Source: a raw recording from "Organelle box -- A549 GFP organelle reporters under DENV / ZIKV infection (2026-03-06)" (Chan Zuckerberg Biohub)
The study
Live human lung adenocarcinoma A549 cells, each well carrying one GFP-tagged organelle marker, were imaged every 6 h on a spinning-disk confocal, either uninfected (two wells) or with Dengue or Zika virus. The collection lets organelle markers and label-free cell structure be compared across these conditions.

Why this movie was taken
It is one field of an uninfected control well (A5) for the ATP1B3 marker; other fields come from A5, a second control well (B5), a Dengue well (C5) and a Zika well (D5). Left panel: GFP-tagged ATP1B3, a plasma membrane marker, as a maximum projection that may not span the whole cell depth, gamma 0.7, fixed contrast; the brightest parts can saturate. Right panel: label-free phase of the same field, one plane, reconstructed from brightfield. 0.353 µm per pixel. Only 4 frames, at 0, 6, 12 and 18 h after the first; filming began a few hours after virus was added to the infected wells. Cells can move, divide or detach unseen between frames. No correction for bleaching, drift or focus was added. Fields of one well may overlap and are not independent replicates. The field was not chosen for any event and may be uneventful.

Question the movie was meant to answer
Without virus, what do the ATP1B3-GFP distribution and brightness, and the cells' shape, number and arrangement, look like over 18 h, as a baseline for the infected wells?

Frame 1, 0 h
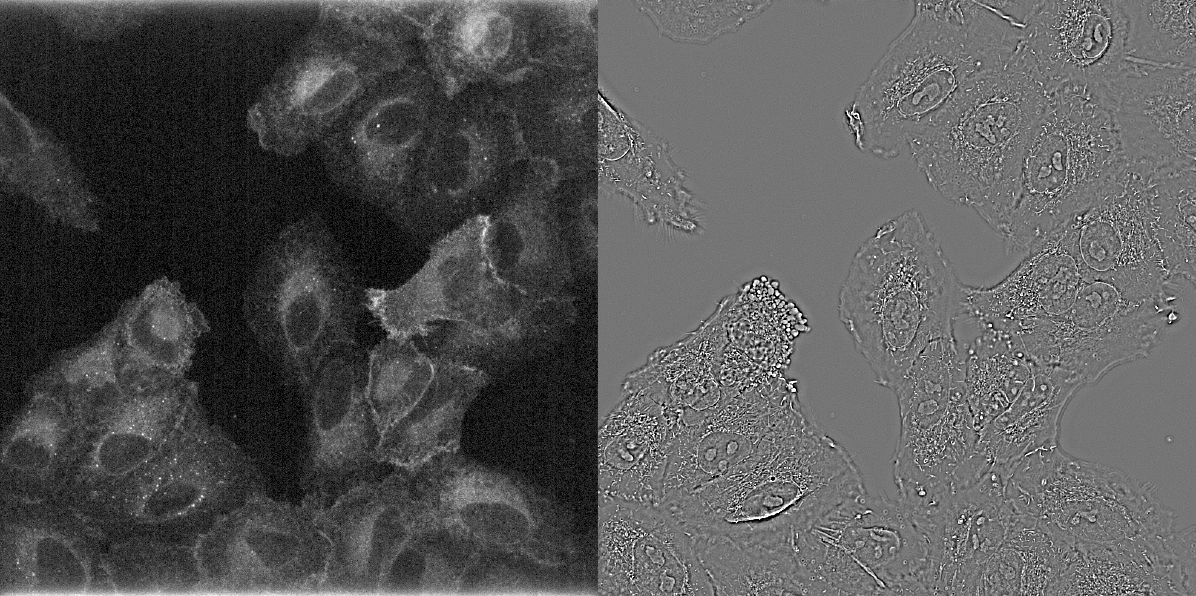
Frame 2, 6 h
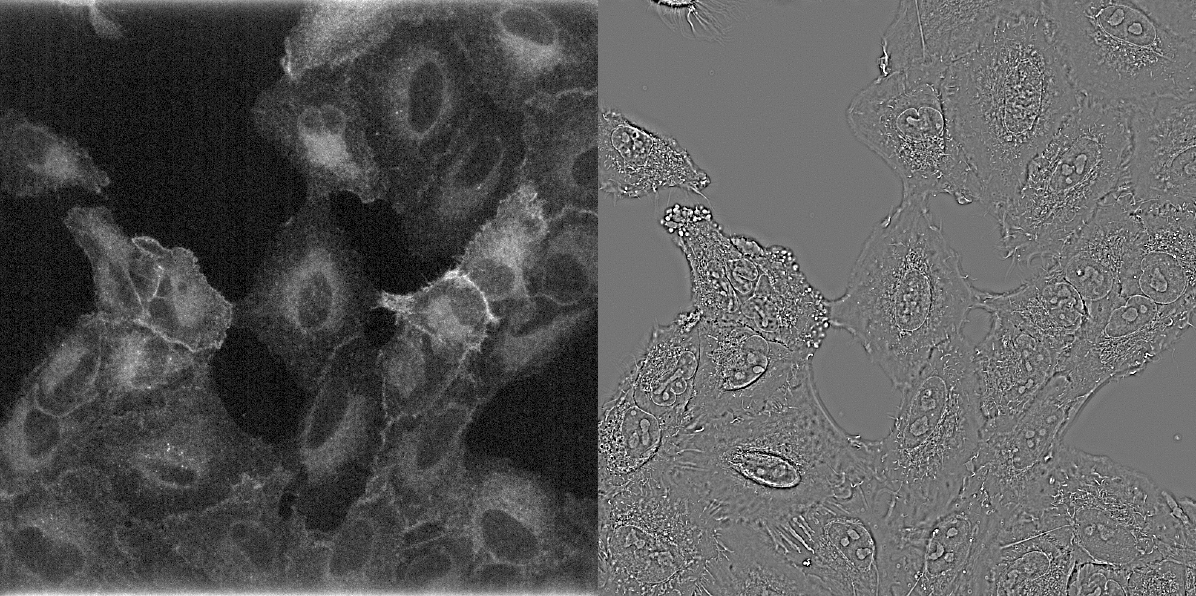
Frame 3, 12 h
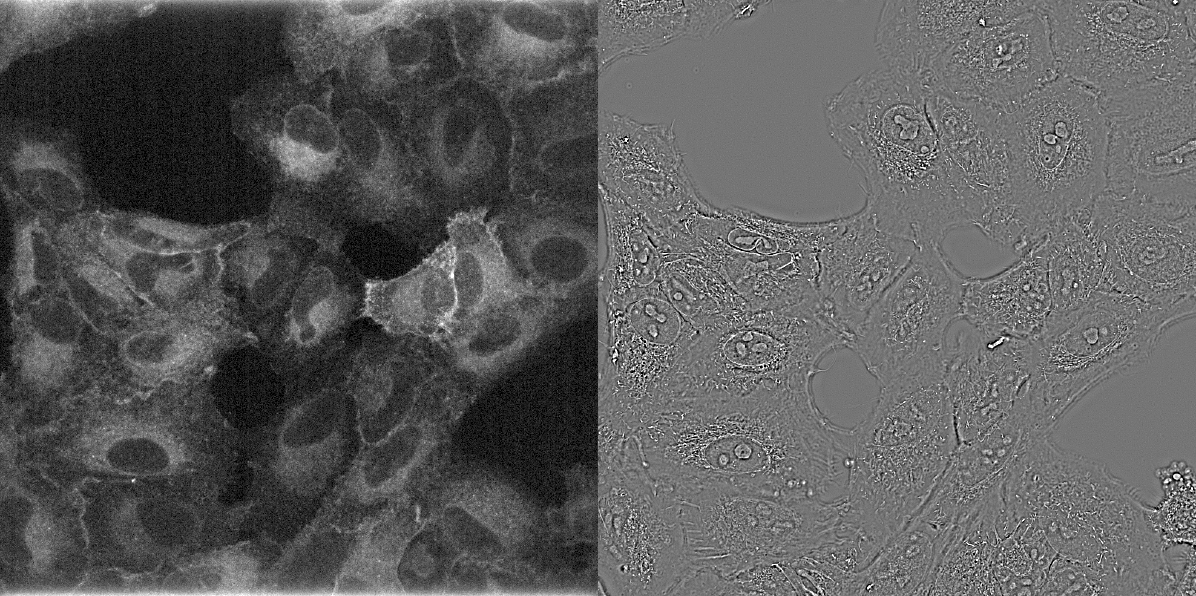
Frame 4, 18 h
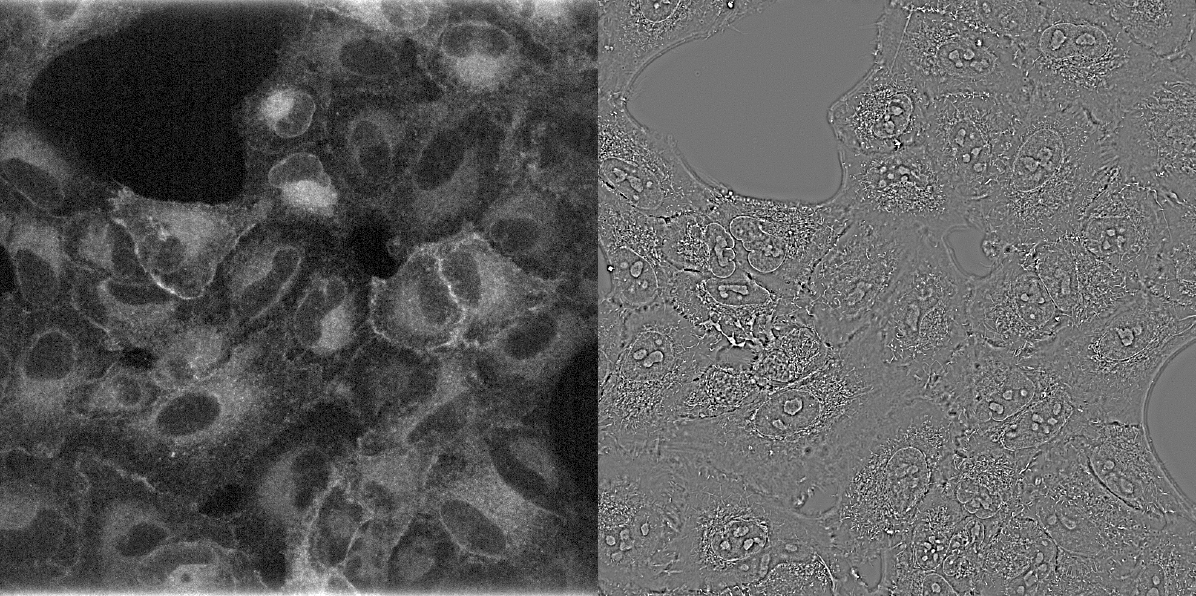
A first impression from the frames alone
ATP1B3 is mainly internal in some bright cells and mainly at the surface in others. Frames: at 12 and 18 h the upper cell and its two apparent successors put most of their ATP1B3 signal into a compact patch beside the nucleus, with a sharp nuclear rim and little distinct cell border. The similarly bright pair shows a strong shared border and ruffled edges without a comparable compact patch. Knowledge: β subunits need the α subunit to leave the ER efficiently, and the nuclear envelope is continuous with the ER. Inference: brightness alone does not set where the pump subunit sits, so cells in one uninfected well may differ in export (α availability, Golgi transit) or in retention at the surface. Such variation could be mistaken for a viral trafficking effect. Cell height and the limited projection depth could also reduce the visible border.

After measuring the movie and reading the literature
Pump marker internal in some cells, surface in others
In one uninfected field, one cell and its two likely daughters keep much of a sodium-pump marker beside the nucleus while two cells of similar total brightness show it at their edges; what causes this is untested, and none of three other uninfected fields has a cell as extreme.

What cannot be tested comes first. Nothing here marks ER, Golgi, surface protein, alpha subunit or infection, and the projection may not span the cell. The cause is therefore open.

What is seen. In uninfected well A5 one spread cell carries a compact ATP1B3-GFP patch against the nucleus, a sharp nuclear rim and hardly any edge. At 18 h two adjacent cells in its place look alike. A bright pair nearby has strong edges and diffuse internal signal. Border/patch is 0.11-0.21 in all 4 views of the first cell and successors and 0.70-1.14 in all 6 views of the pair; ranges after jittering the outlines do not overlap. Total light overlaps, though mean brightness is higher in the pair. This is one presumed lineage against one pair.

How general. Among bright peaks in three other uninfected movies, 0 of 117 are as extreme as the first cell (5 of 58 in the main movie). With a looser cut 9 of 117 pass, all in B5_0. Border/patch fits one population; patch/surround slightly favours two. One B5_0 cell has both a patch and a clear border, so the two features do not exclude each other. Bright cells tend to have brighter borders too, significantly in 3 of 4 uninfected fields.

What it may mean. A rim suggests some marker in the ER. Unassembled beta subunits are kept there and surplus beta1 accumulates there. Different export or retention is thus reasonable but unshown. Architecture may do much of it: GFP follows granular phase texture in the first cell (r 0.62-0.77) and at 18 h also in the pair (0.58-0.59), and the first cell is twice as spread at 12 h. With areas matched at 18 h the difference remains, which speaks against spreading alone but not against height or projection depth. Recent division cannot explain the mother.

Use as a baseline. Similar extremes occur in 13 of 101 peaks in the two infected movies, and at the loose cut rise from 2/11 to 11/19 (Dengue) and 0/4 to 4/9 (Zika), without a rise in uninfected fields. Flaviviruses gather ER beside the nucleus. So one such cell is weak evidence of infection; a rising fraction might be better, but only one field per virus was seen. Carry-over of virus is unlikely, because the patch is there at 0 h and neighbours do not follow, but cannot be excluded.

Source. No paper exists and the record does not report it. Nearest is the ER-assembly review; only this single-cell beta3 example was not found.

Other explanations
1. Cell height, spreading, organelle crowding and the limited projection depth, alone (about 0.27). Could produce a patch where the cell is thick, and could omit edges outside the projected depth. For: patch follows phase texture in U; U at 12 h covers 1482 µm² against 629-727 for P. Against: at 18 h areas match (800-823 against 783-796 µm²; hand outlines, uncertain for U) while the ratios stay apart (0.11 and 0.20 against 0.81-0.89). Not excluded without stacks.

2. Recent division: rejected for the mother, whose patch is there at 0-12 h; possible contribution in the 18 h successors (about 0.05).

3. Shared-border geometry: two apposed membranes look bright. Not the sole cause, since P's outer edges read 0.70-1.14; it inflates the shared border.

4. Virus carry-over into well A5 (about 0.05). For: U-like extremes are otherwise seen only in the infected movies (13 of 101 peaks against 0 of 117 in the other uninfected movies). Against: patch already present at 0 h, a few hours after virus was added to other wells; no rise in neighbours (loose cut 3/11, 2/12, 2/18, 4/17), while DENV goes 2/11, 4/19, 8/21, 11/19 and ZIKV 0/4, 2/8, 4/10, 4/9; one cell, apparently dividing. Cannot be tested: no infection channel.

5. Display, saturation, focus or drift (under 0.02): both cell types are in the same frames with fixed contrast, and phase detail is sharp.

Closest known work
Nearest opened: PMC8192048 (passages), review: only assembled alpha:beta complexes leave the ER; retention is cell-specific and presumably depends on alpha:beta ratio. Same principle. Left as new: a single-cell example for beta3-GFP within one untreated A549 culture, cause unshown.
PMC11242325 (passages): excess beta1 is partly ER-retained in 293 cells; bulk blots, beta1.
PMC7073107 (passages): high CO2 causes ER retention of beta in A549 and rat alveolar cells; a treatment effect, not untreated variation.
PMC5918999 (passages): a large intracellular beta1 pool remains after alpha1 overexpression; says other limits exist.
PMC10754076 (passages): ZIKV concentrates ER in perinuclear compartments, compared with matched regions of uninfected cells; an ER reporter, not the pump.
PMC7949067 (passages): beta1 ER retention with mutant alpha3; mutants, not wild type.

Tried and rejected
First patch detector also marks borders and ordinary perinuclear zones: rough guide only. First ridge score was about 0.22 everywhere and not checked on known cells: dropped; its compactness-ridge correlation was near zero except B5_5 (-0.31) and ZIKV (-0.20).
Ray score separates U (0.15-0.17) from P (0.25-0.60) but the margin is narrow: one P cell reads 0.25 at 6 h, under the field median. It picks up nuclear rims and neighbours' borders and misses dim cells. The B5_0 cell with patch and clear border (0.62-0.65 by hand) reads only 0.26.
Negative correlation of border/patch with patch/surround: rejected, patch brightness enters both. Absolute border against patch brightness: rho 0.33 (p 0.012), 0.73, 0.66 and 0.33 (p 0.07) in uninfected fields; 0.22 (p 0.07) and 0.23 (p 0.22) in infected. No trade-off, but overall expression could drive it.
My first filing called the U-like pattern common in another uninfected well; that holds only at the loose cut and is withdrawn for the strict one. Claim of equal mean brightness also withdrawn.
Infected trends rest on one field per virus.

